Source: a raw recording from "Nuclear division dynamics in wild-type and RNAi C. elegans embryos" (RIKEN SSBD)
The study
A collection of 3D time-lapse DIC recordings of early C. elegans embryos, either wild type or with one gene silenced by RNAi, made to measure nuclear division dynamics.

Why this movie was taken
It is one of the wild-type (N2) recordings in the collection, with no gene silenced; it was not chosen for any particular event. Imaging is label-free DIC, so there is no fluorescent marker and contrast comes from optical differences within the embryo. The six panels are six focal planes of the same embryo, 3.5 µm apart, in reading order (left to right, top row then bottom row); a nucleus can pass from one panel to the next, and the same nucleus may show in neighbouring panels. Material between or outside these planes may be missed. Scale 0.158 µm per pixel. Anterior is not marked. Frames are 40 s apart, from 0 to 118.7 min of recording; time since fertilisation is not recorded. Each frame was shrunk and divided by its median brightness, so overall brightness changes over time are not meaningful. 21 frames are missing from this copy and appear black; these are not events in the embryo.

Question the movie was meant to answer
When and where do nuclei divide in an untreated early embryo, and how do their number, position and timing change over the recording?

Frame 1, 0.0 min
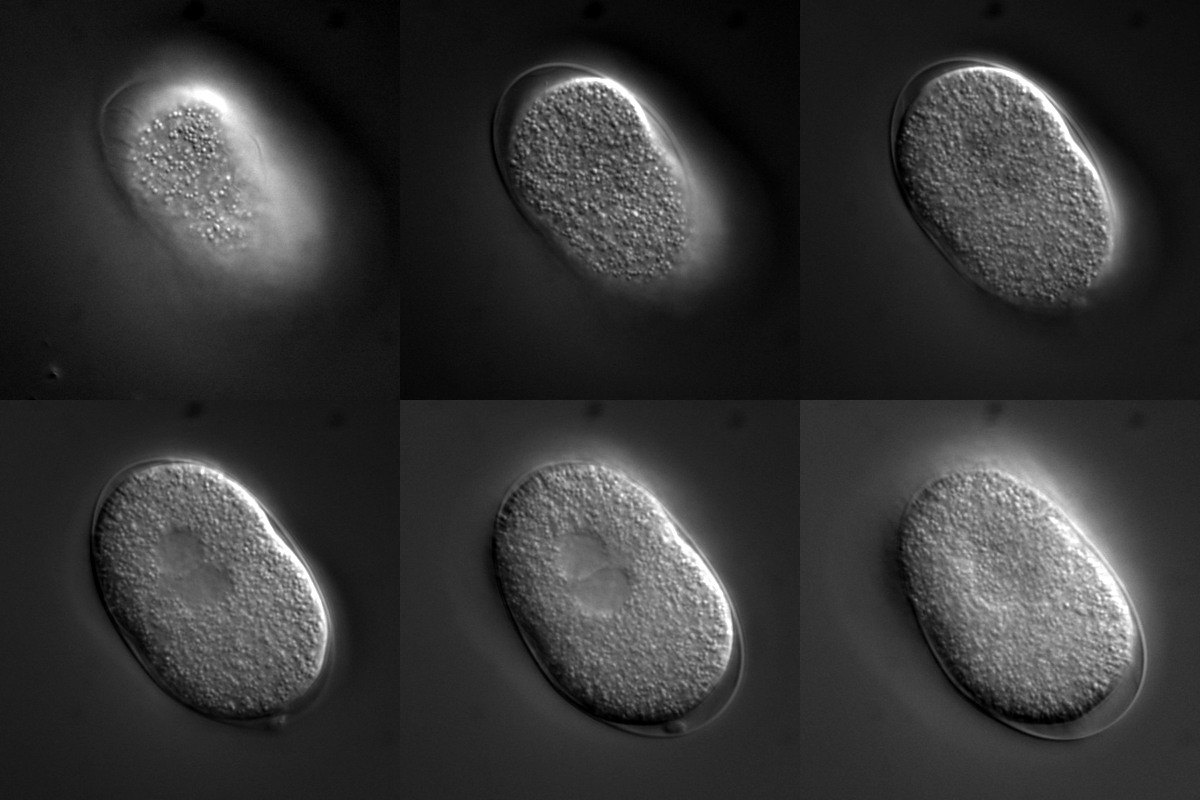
The embryo is a one-cell *C. elegans* zygote (P0) inside its eggshell, with the egg and sperm pronuclei already together but not yet in mitosis. Yolk and lipid granules pack the cytoplasm and make it rough in DIC. The pronuclei exclude them, so they stand out in the two deeper planes as two smooth, abutting discs with a boundary still between them, which suggests that both nuclear envelopes are largely intact. No spindle or cleavage furrow is visible.

From other work, microtubules from the sperm-derived centrosomes bring the pronuclei together, usually in the posterior half. The pair then centres and rotates, placing the centrosomes on the long axis. The envelopes break down, and PAR polarity pulls the spindle posteriorly, giving a larger AB and a smaller P1. Later divisions are asynchronous, with AB descendants generally leading the P lineage.

Here the pair lies slightly off centre along the long axis, so centration may be unfinished. The nearer end is perhaps posterior, and a small body at the opposite end, possibly a polar body, would fit that. The first division's asymmetry can test this guess. With no gene silenced, the recording can show the normal timing, position and number of nuclear divisions.

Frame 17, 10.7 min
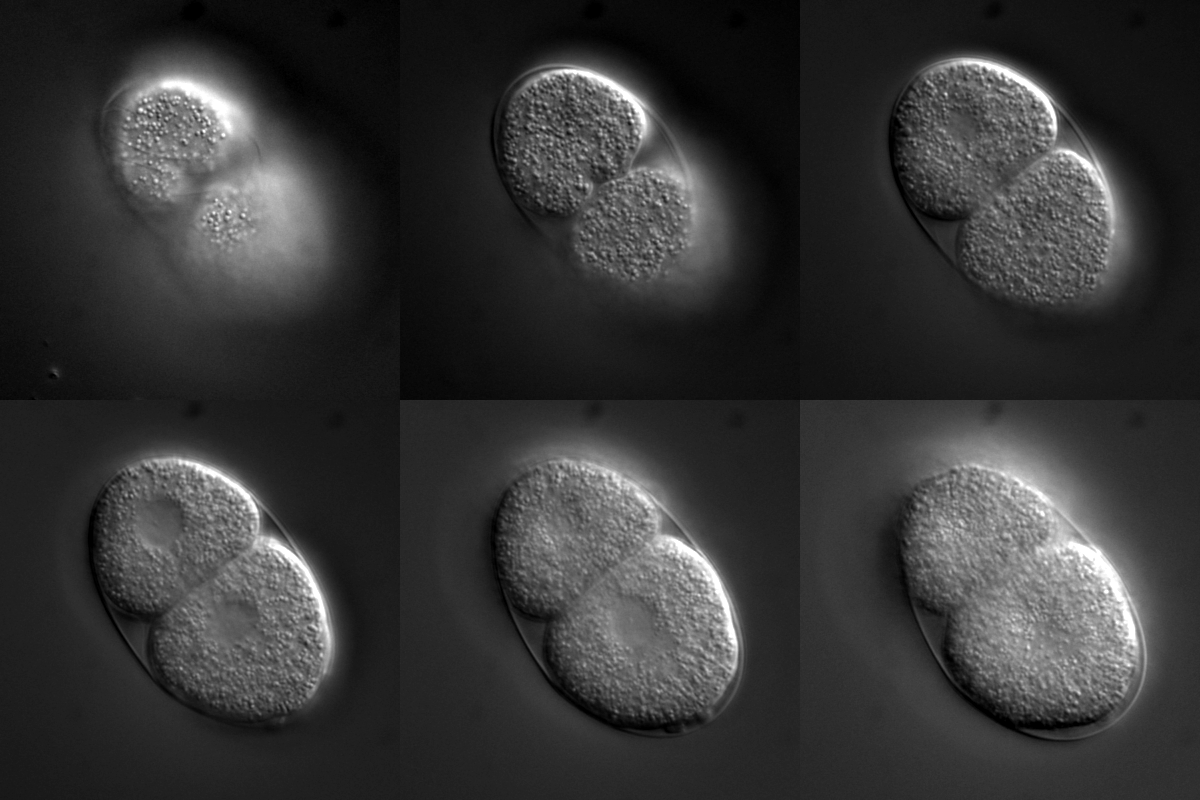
P0 has completed its first mitosis and cytokinesis, making two unequal cells, each with a re-formed nucleus. The joined pronuclei reached the cell centre by 2.0 min, so centration was indeed unfinished. Their discs gave way to a faint, granule-poor zone along the long axis by 3.3 min, fitting envelope breakdown and spindle assembly. By 5.3 min faint clear areas lay toward both ends, probably the separating spindle poles and chromosomes. The furrow cut through between 5.3 and 8.7 min, presumably by actomyosin contraction, and both nuclei are distinct by 10.7 min.

The cell toward the possible polar body has the larger maximal section, so it is probably AB and its sister P1; the embryo's tilt makes the size comparison approximate. This supports the guess that the pronuclei began nearer the posterior.

One correction: a shallow flank indentation was already present at 0.0 min and gone by 2.0 min, probably a regressing pseudocleavage furrow.

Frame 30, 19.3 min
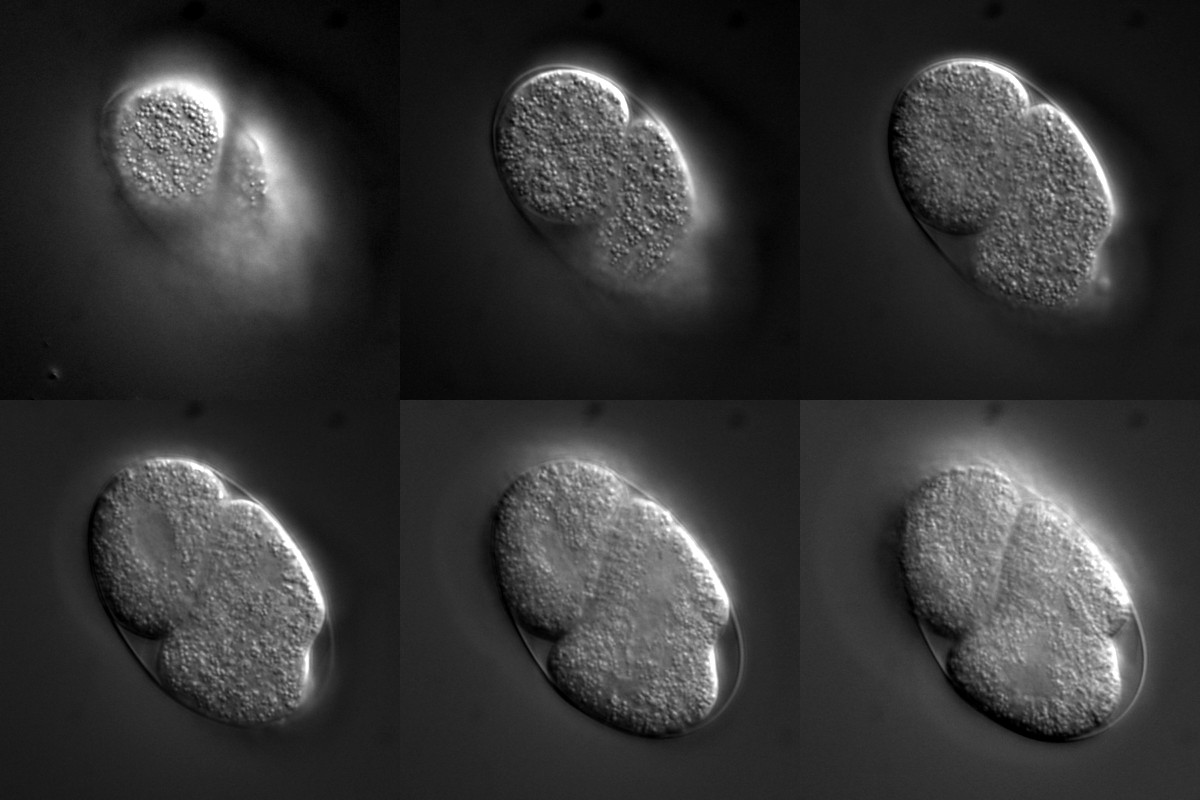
AB has entered mitosis ahead of its sister and is now elongating and furrowing, which supports the earlier identification: the larger cell divides first, as expected for AB. Both nuclei enlarged into clear discs by 13.3–14.7 min, fitting interphase growth and replication. AB's disc then shrank to a smaller clear patch by 16.7–18.0 min, probably as its envelope broke down and the spindle assembled.

The shape change was abrupt: AB was still rounded at 18.0 min, but by 19.3 min it has stretched alongside P1, with granule-poor areas toward both ends that probably mark separating spindle poles and chromosomes. A furrow indents its outer flank, but no complete partition is visible, so cytokinesis is unfinished. AB's spindle normally starts transverse; the tight eggshell probably forces it to skew as it elongates, making the AB–P1 contact oblique.

P1 remains undivided. Its clear zone is now fainter and elongated, perhaps marking early mitosis, though its stage is uncertain.

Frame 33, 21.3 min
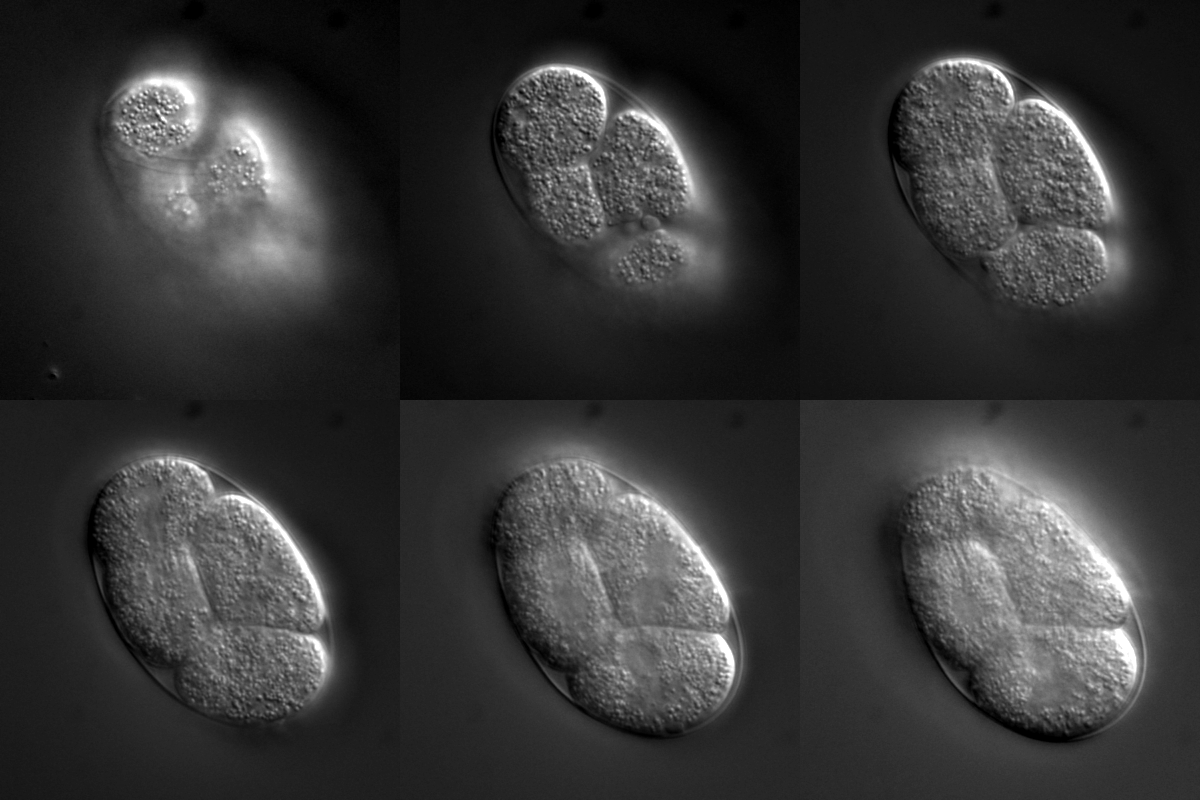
P1 has followed AB into division about two minutes later, taking the embryo to an essentially four-cell arrangement. AB's furrow cut inward from its outer flank and a partition separated its daughters by 20.7 min. P1 was elongating along the embryo's long axis by then but was undivided; at 21.3 min a boundary crosses it, clearest in the shallower planes, so cytokinesis may be unfinished deeper down. P1's faint zone at 19.3 min was therefore probably a mitotic spindle.

From other work, polarity-dependent differences in mitotic regulators and DNA replication checkpoint activity delay P1, and its spindle rotates onto the long axis.

AB's skewed division leaves ABp alongside the P1 daughters and ABa at the presumed anterior end. By position, the P1 daughter touching ABa is probably EMS and the far one P2, placing P2 against ABp. Faint discs in AB's daughters suggest re-forming nuclei. A small round body, perhaps a polar body, now sits in the groove between them.

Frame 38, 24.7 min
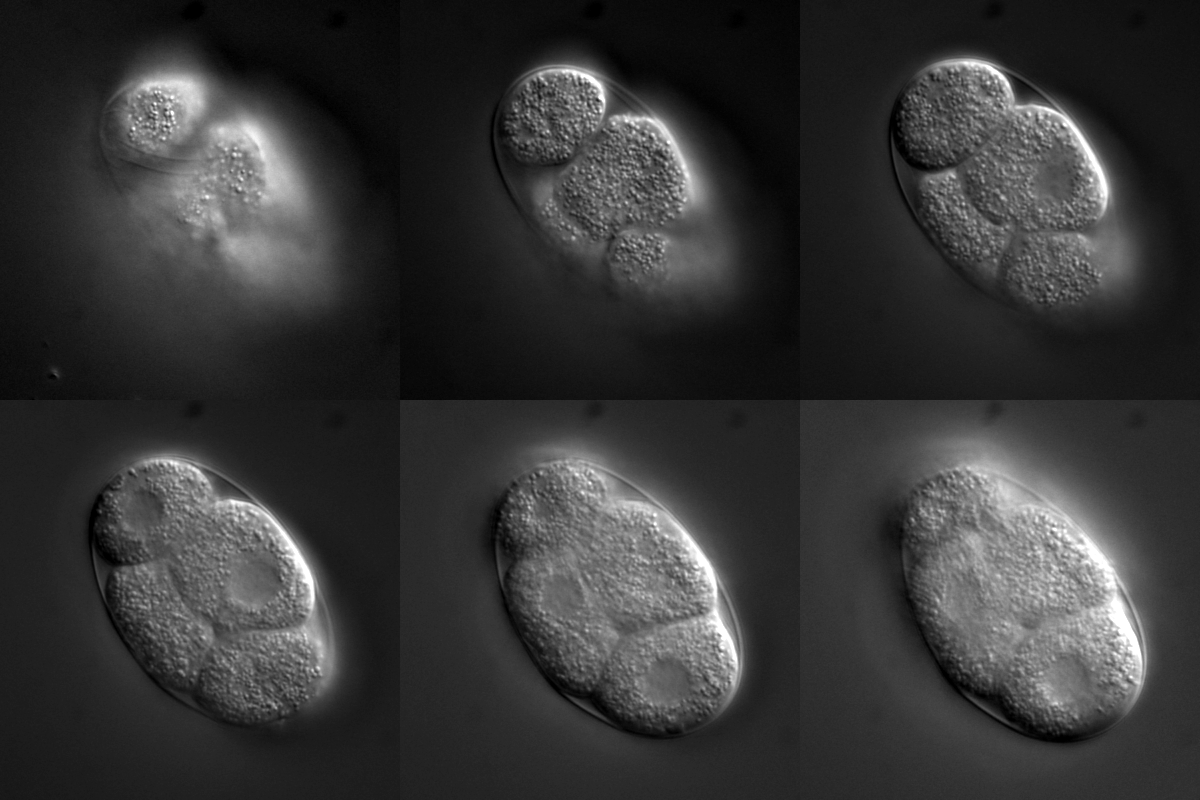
P1 finishes cytokinesis and the embryo enters interphase with four cells and four re-formed nuclei. The P2–EMS partition, clearest in shallower planes at 21.3 min, is sharp in deeper ones by 22.0 min. Nuclear discs are distinct in both AB daughters by 22.7 min, then in EMS at about 23.3 min; P2's disc is faint at first and clear by 24.7 min. The AB daughters' discs also look larger, so their earlier division has probably given them a head start in nuclear growth.

The cells also repack. P2 rounds up, while ABp broadens over EMS in the shallow planes, its nucleus shifts shallower and EMS's outline recedes there. Probably cortical tension, adhesion and the confining eggshell drive this settling into the compact diamond. ABp now contacts both EMS and P2, supporting the assigned identities; ABp's side would be dorsal and EMS's ventral. All four cells are cut together in the middle planes, so we probably see the embryo roughly from the side, tilted so that ABp lies slightly shallower than EMS. In other work, P2 contact provides Notch signalling to ABp and Wnt signalling to EMS (PMC7972452); neither is visible here.

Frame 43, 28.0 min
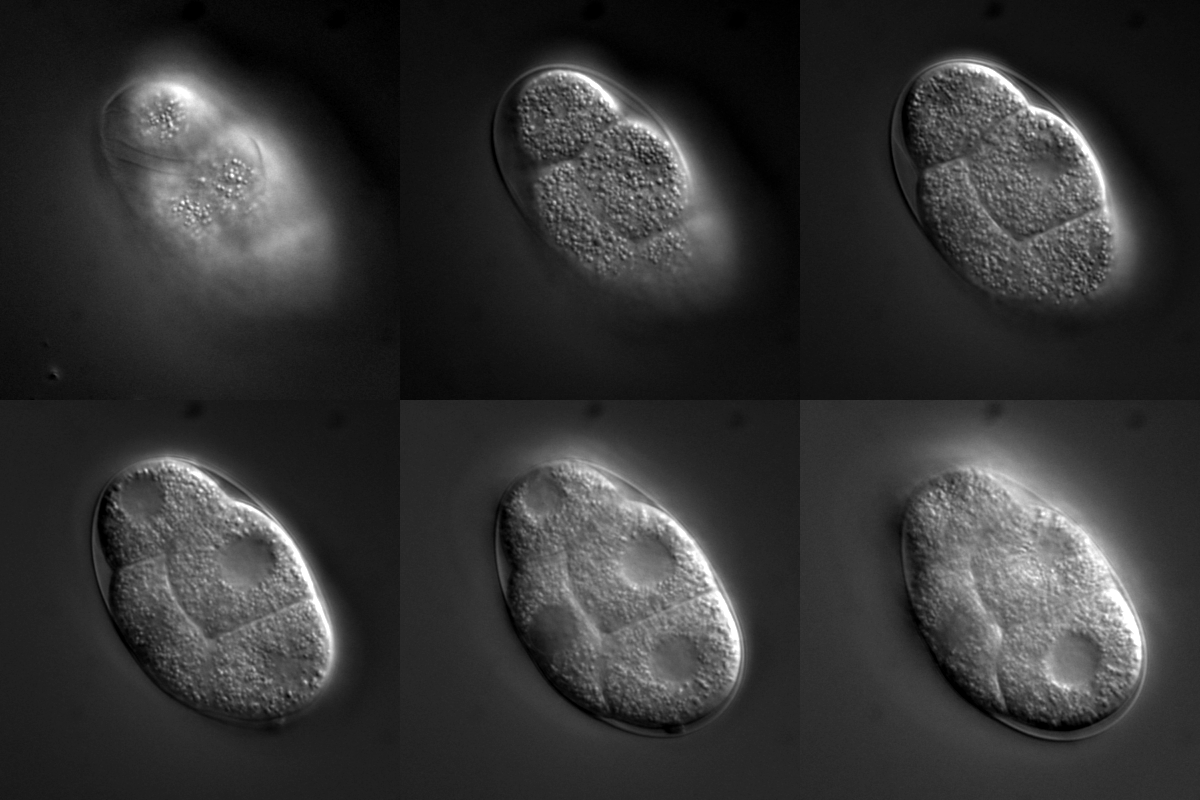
The four cells stay in interphase and compact against one another; no nucleus divides. All four nuclear discs persist. Those of ABa, ABp and P2 change little, at roughly 7–8 µm across, while EMS's faint disc becomes broader and more distinct. EMS is probably still building up its nucleus after its later birth, through nuclear import and chromatin decondensation during replication.

The cells also reverse the rounding that followed cytokinesis. ABp and ABa flatten into a long, straight contact, EMS wraps along ABp, and the grooves between P2 and ABp and between ABp and ABa become shallower, mostly from 26.0 min. Falling cortical tension after division, with cadherin adhesion in a tight shell, is the likely cause. The border between EMS and ABa fades in middle planes but remains in the deepest, so it is probably tilted rather than lost; the EMS–P2 border stays sharp at the posterior end.

EMS now spreads back into shallow planes while ABp's nucleus moves deeper, so the four-cell diamond is probably tilting slowly inside the shell.

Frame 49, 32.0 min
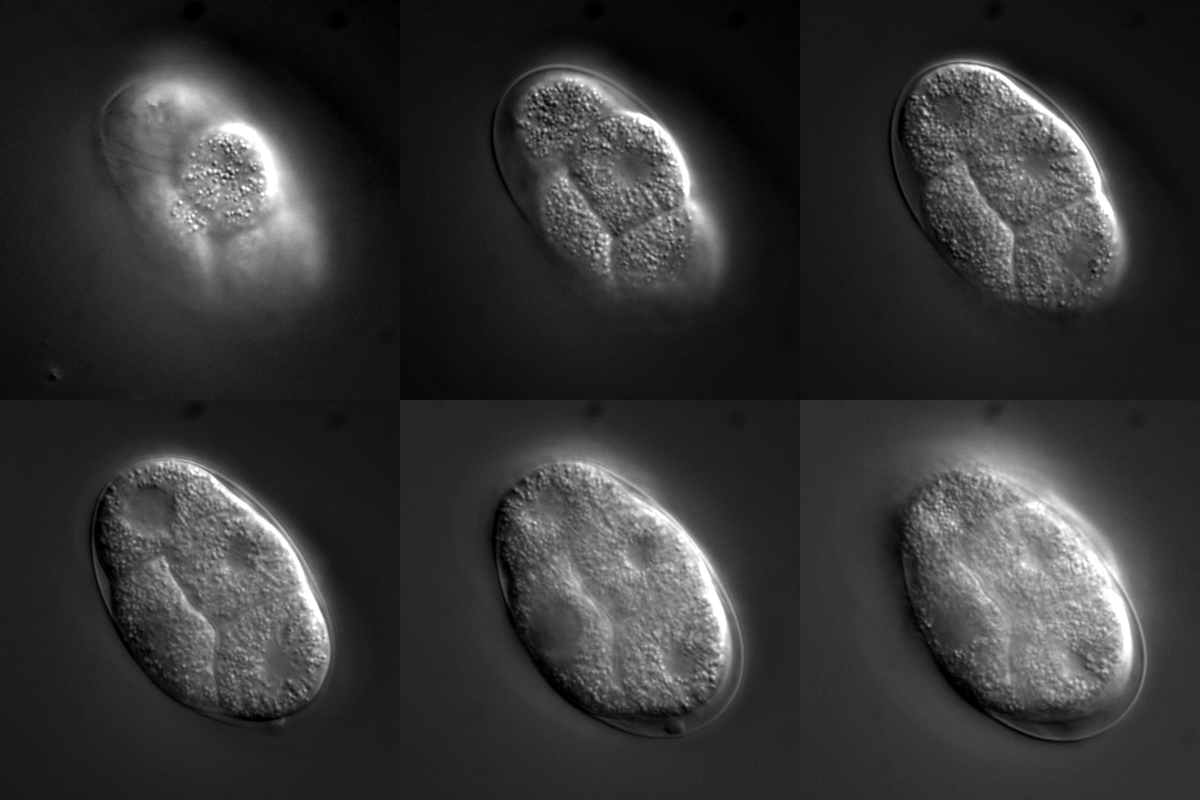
The two AB daughters have probably entered mitosis together, with spindles pointing largely through the focal planes. Their nuclear discs, about 8 µm across at 28.0–28.7 min, lose their edges and shrink to under 7 µm by 30.7 min. At 32.0 min each cell holds small clear areas in much the same position through most of the depth, while ABp bulges abruptly into the shallowest plane. Lengthening spindles seen end-on would explain this, and in other work both ABa and ABp divide roughly left-right, so we are probably viewing the embryo near that axis. No furrow is visible, and an end-on one would be hard to see.

The P1 daughters lag. P2, at the posterior end, keeps a broad, clear nucleus, and EMS's disc persists in the deeper planes but blurs. This fits the AB lineage's faster cycle.

The neighbours shift too, mostly between 30.7 and 32.0 min. P2 withdraws from the shallowest plane, and the border between EMS and ABa becomes sharp in shallow planes. The cells have probably tilted or rolled inside the confining shell, so ABp's bulge is only partly evidence of mitosis.

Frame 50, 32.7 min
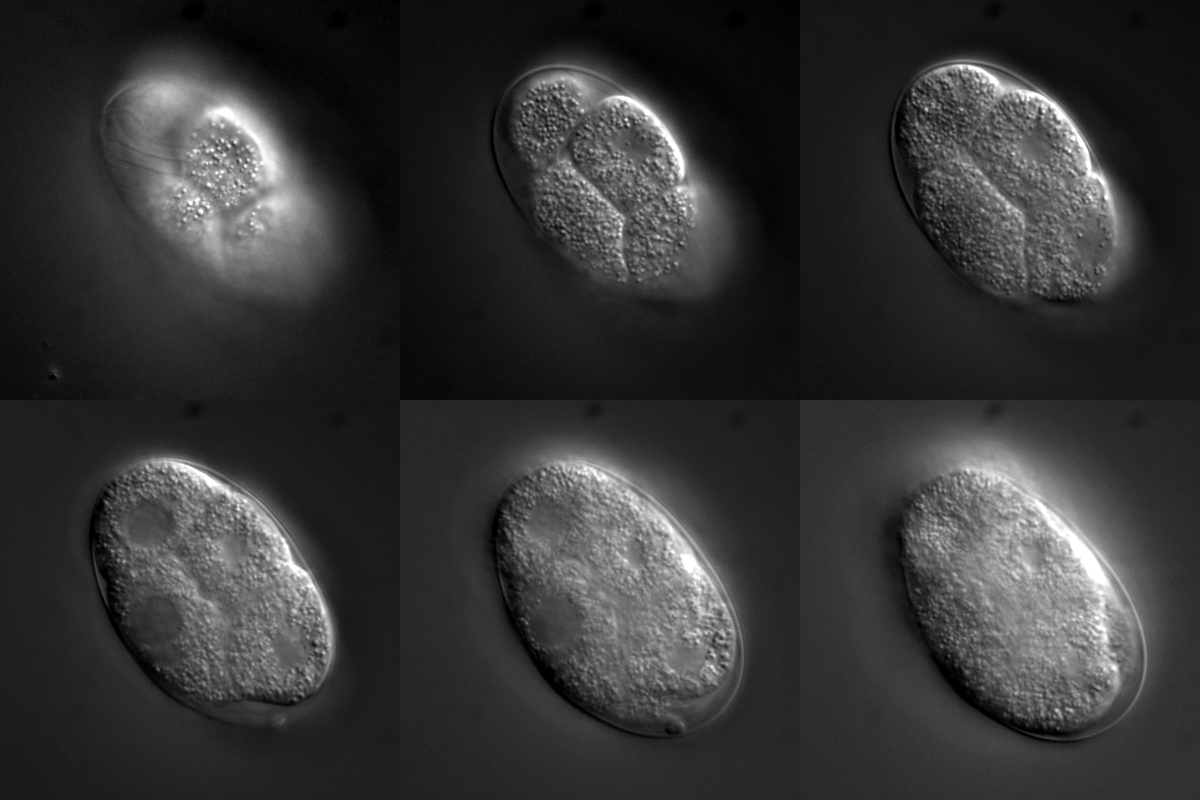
The AB daughters approach cytokinesis while the cells roll inside the shell; no division is visibly complete. ABp keeps small clear areas in line through several planes, which fits an end-on spindle or separating chromosomes. ABa, at the anterior end, has pulled away from the shell, and a notch cuts into its anterior margin in the middle planes, probably the start of a furrow running across the line of sight.

EMS and P2 keep broad nuclear discs, so their envelopes are probably still intact and the P1 daughters remain behind the AB cells.

EMS and ABa now reach the shallowest plane, where ABp's contact patch has shrunk. EMS's disc, best seen in the two deepest planes at 30.7 min, is now sharp one to two planes shallower, while the deepest plane loses most cell borders. Because the shell stays in place, the cells are probably turning within it, EMS's side moving up. P2 and ABp meet at a deeper groove, and the ABp–ABa notch remains marked. Rising cortical tension in the dividing AB cells probably contributes, though the roll alone could expose these grooves. The roll also explains ABp's retreat from the shallowest plane.

